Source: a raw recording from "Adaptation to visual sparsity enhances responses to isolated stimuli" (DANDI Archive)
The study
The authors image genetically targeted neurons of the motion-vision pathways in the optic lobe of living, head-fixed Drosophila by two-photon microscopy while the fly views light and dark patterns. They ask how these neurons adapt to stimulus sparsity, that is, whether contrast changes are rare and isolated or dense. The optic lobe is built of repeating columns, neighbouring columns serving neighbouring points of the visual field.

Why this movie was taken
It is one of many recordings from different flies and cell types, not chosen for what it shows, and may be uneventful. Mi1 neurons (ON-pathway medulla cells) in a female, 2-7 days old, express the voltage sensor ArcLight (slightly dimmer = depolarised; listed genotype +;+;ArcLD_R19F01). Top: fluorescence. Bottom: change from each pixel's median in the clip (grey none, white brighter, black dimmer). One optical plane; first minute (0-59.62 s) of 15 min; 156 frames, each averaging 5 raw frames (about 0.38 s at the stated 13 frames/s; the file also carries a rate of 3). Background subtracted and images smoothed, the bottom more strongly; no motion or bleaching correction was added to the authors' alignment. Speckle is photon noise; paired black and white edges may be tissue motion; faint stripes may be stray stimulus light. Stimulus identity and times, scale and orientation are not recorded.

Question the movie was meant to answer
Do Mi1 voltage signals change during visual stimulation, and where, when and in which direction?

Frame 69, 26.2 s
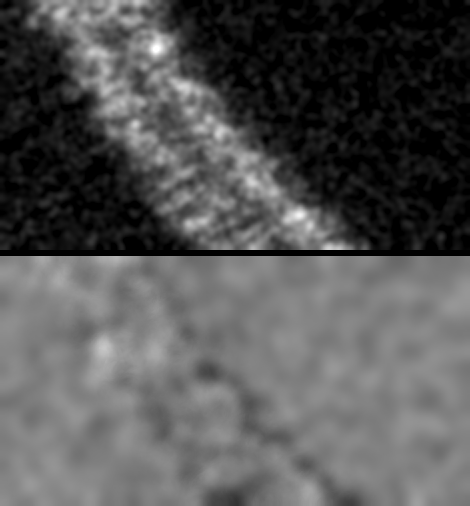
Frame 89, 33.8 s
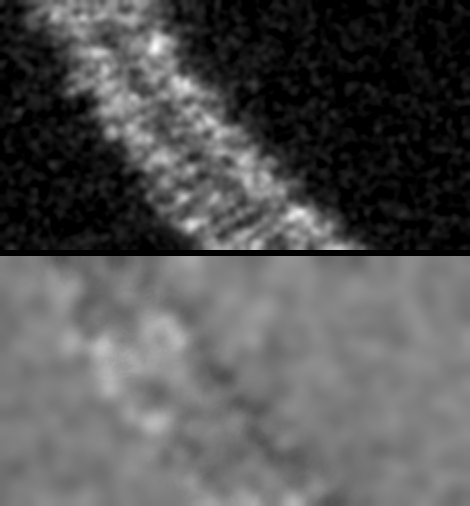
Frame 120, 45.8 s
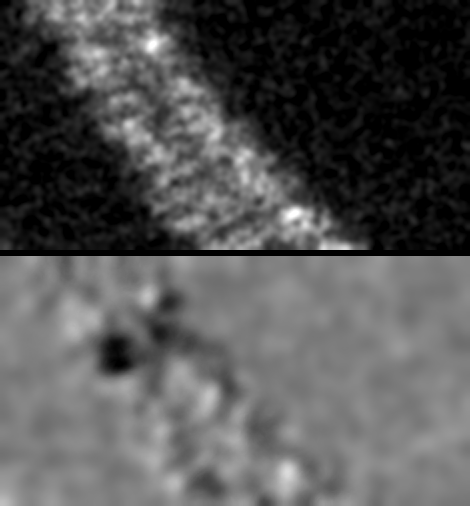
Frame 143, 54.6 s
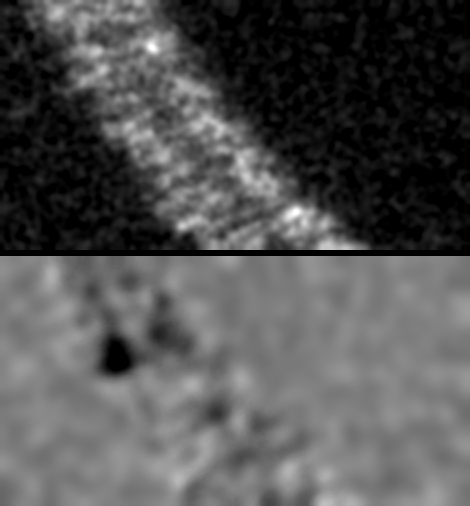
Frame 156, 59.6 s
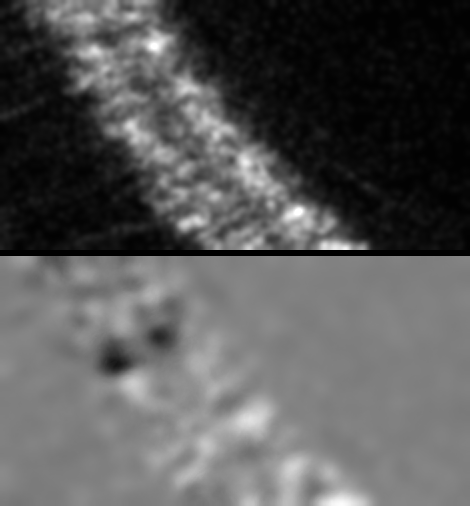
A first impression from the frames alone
A narrow column-aligned group loses signal in both strata over about 2 s and stays dim. Seen: from about 40.0 s, in darkness, two compact spots darken together. They are deep by 42.3 s and last to the end. The kymograph shows a sharp-edged band, and the fluorescence image shows a notch in one stratum. At 42.3-44.2 s a dark bridge links the spots along the neurite direction; later they are more separate and of unequal depth, and by 59.6 s both are shallower. A pale rim appears beside the deeper spot. Inference: the notch, the pale rim and the band shift from about 38.5 s favour local displacement or an unlabelled structure running along the columns, such as a trachea or swollen glia, moving into the plane or light path. Lasting depolarisation, local damage or loss of sensor signal in a few Mi1 cells is less likely but would be more important.

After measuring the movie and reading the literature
One column of fly visual neurons abruptly dims
Once in one fly, about 40 seconds into the recording, a strip about one to two repeating units wide in the visual brain lost roughly 30% of its voltage-sensor light over four to five seconds and stayed dim to the end of the clip; the tissue had shifted slightly about two seconds earlier, and whether the cells or the optics changed is not known.

This is one event, in 1 of 5 Mi1 movies, and its cause is untested: there is no reference label, no second plane and only the first minute. What follows is a well-measured loss with two nearly equal explanations.

Mi1 is a columnar medulla neuron, one per column, with arbors in separate strata (established knowledge). An event confined to one column but spanning its strata therefore suggests a single cell, though identity is inferred.

The band first moved. Between 37.7 and 38.5 s all four surrounding tiles shifted together by about (-0.8, -1.3) px and stayed. Over two seconds later a strip dimmed, with midpoints at 40.5 and 40.2 s in the two strata and 10-90% times of 5.0 and 3.6 s. After registration the two dark spots and their bridge become one strip 12-16 px wide along the column direction, about one column, perhaps two. Stratum 1 falls to 0.67 and stratum 2 to 0.73; the ring stays at 1.00. None of 112 placements elsewhere left 0.975-1.049. The loss stays level, with a slight rise in the last two seconds.

The first reader favoured local displacement or an unlabelled structure. Movement is real and leads, which supports part of that. But it was shared by the whole band, and light lost from the strip did not appear beside it, so the pale rim is probably the global shift. Texture persists at about two-thirds brightness, unlike an object pushing neurites apart. The fibre in line with the strip fades to 0.54-0.75 and that on one side does not, but the other side's fibre loses about a quarter, and fibre timing is unresolved.

I lean, narrowly, to a change within the Mi1 cell(s) of about one column. Voltage alone is strained: ArcLight dims about 34% for 100 mV. Acidification or injury could contribute (inference). The strip still dims by about 4% in lit epochs, against full block unless neighbours supply that signal. The strongest rival is a focal or optical change at this column after the movement. A larger shift in the same direction at frames 1-9 dimmed the site only 5%, which weakens it; equally deep patches accompanying larger shifts in rec_16123866 support it.

Averaging five frames, smoothing and median subtraction cannot make a column-bounded loss of 17 s, which is present in the fluorescence panel itself; they limit timing to about 0.4 s. Imaging one plane could: a change in depth is invisible. The excerpt hides any recovery.

The event is not locked to the 4-s light cycle. The source article could not be read; its abstract mentions nothing similar.

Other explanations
1. Out-of-plane local change, or an absorbing/scattering structure (trachea, glia) coming over the column after the movement; about 43%. For: movement leads by over 2 s and persists; fractional light response is retained, as shading predicts; a proportional loss with kept texture also fits shading; a neighbouring fibre loses 22-26%; small dip at frames 1-9; equally deep movement-linked patches in rec_16123866. Against: a larger shift in the same direction at frames 1-9 cost only 5%; a remote shadow should be blurred, not column-edged (inference); no push or gain beside the strip. Not excluded: there is no z information.
2. In-plane displacement alone; about 4%. Rigid registration does not restore the signal and surroundings do not gain. Flexible optical flow absorbs none to most of it as its stiffness is relaxed (stratum 1 residual 0.68, 0.87, 0.94), the last two by 3-5 px local warps; not diagnostic.
3. Normal visual response of one column; about 3%. One event in about 14 light cycles, lasting 17 s or more.
4. Display, averaging, background subtraction, splice or ordinary bleaching; about 5%. Columns on both sides stay at 0.97-1.02.

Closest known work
Nearest opened: PMC4242678 (by passage): ArcLight -30 to -40% per 100 mV, two-photon -34%, built on a pH-sensitive protein. Same sensor family; cultured cells and imposed steps. Left as new: an unprompted loss of similar size lasting at least 17 s, bounded by a column, in a living fly.
PMC3236231 (opened by passage): anoxia-induced potassium surges and depolarisation in the fly brain. Same idea of abrupt loss of ion balance; differs in being evoked and measured with electrodes, not one column.
PMC3753266 (opened by passage): tracheal branches and air sacs of the fly eye and optic lobe. Relevant to the shadow rival; fixed tissue, no imaging artefact.
PMC7318612 (abstract only): axial-motion artefacts in two-photon imaging, mouse. Same class as rival 1.
PMC12214772 (abstract only): tissue movement and intervening tissue change captured fluorescence. Same class as rival 1.
None of what was read reports a single-column lasting loss in a medulla cell. The search was short and the last tracheal query was not run.

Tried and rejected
Phase correlation for local motion: biased toward zero shift, replaced by gain-tolerant least-squares registration. Two-step kinetics suggesting two cells: not favoured. Frame jitter explaining the dimming: weak correlations (-0.37 to 0.15 before, -0.29 and -0.11 after), but with the biased shifts, so not decisive. Optical flow: inconclusive. Loss of light response in the strip: raw amplitudes fell from -10.5 to -8.7 and -15.7 to -10.4 while the rest of the band rose from -13.6 to -16.5; too noisy to decide. Fibre timing: averaged over a fixed box, the aligned fibre falls more slowly than the strip (0.86 +/- 0.10 at frames 105-108, 0.74 +/- 0.07 at 113-130), so simultaneity is not shown; the fibre at the other side was already at 0.83-0.87 before the dimming and at 0.73 in frames 1-9, so its loss follows motion at least partly. Net-loss ratio in other movies did not separate the event from motion patches in rec_16123866, so motion-corrected windows were used. A search on tracheal imaging was not available.

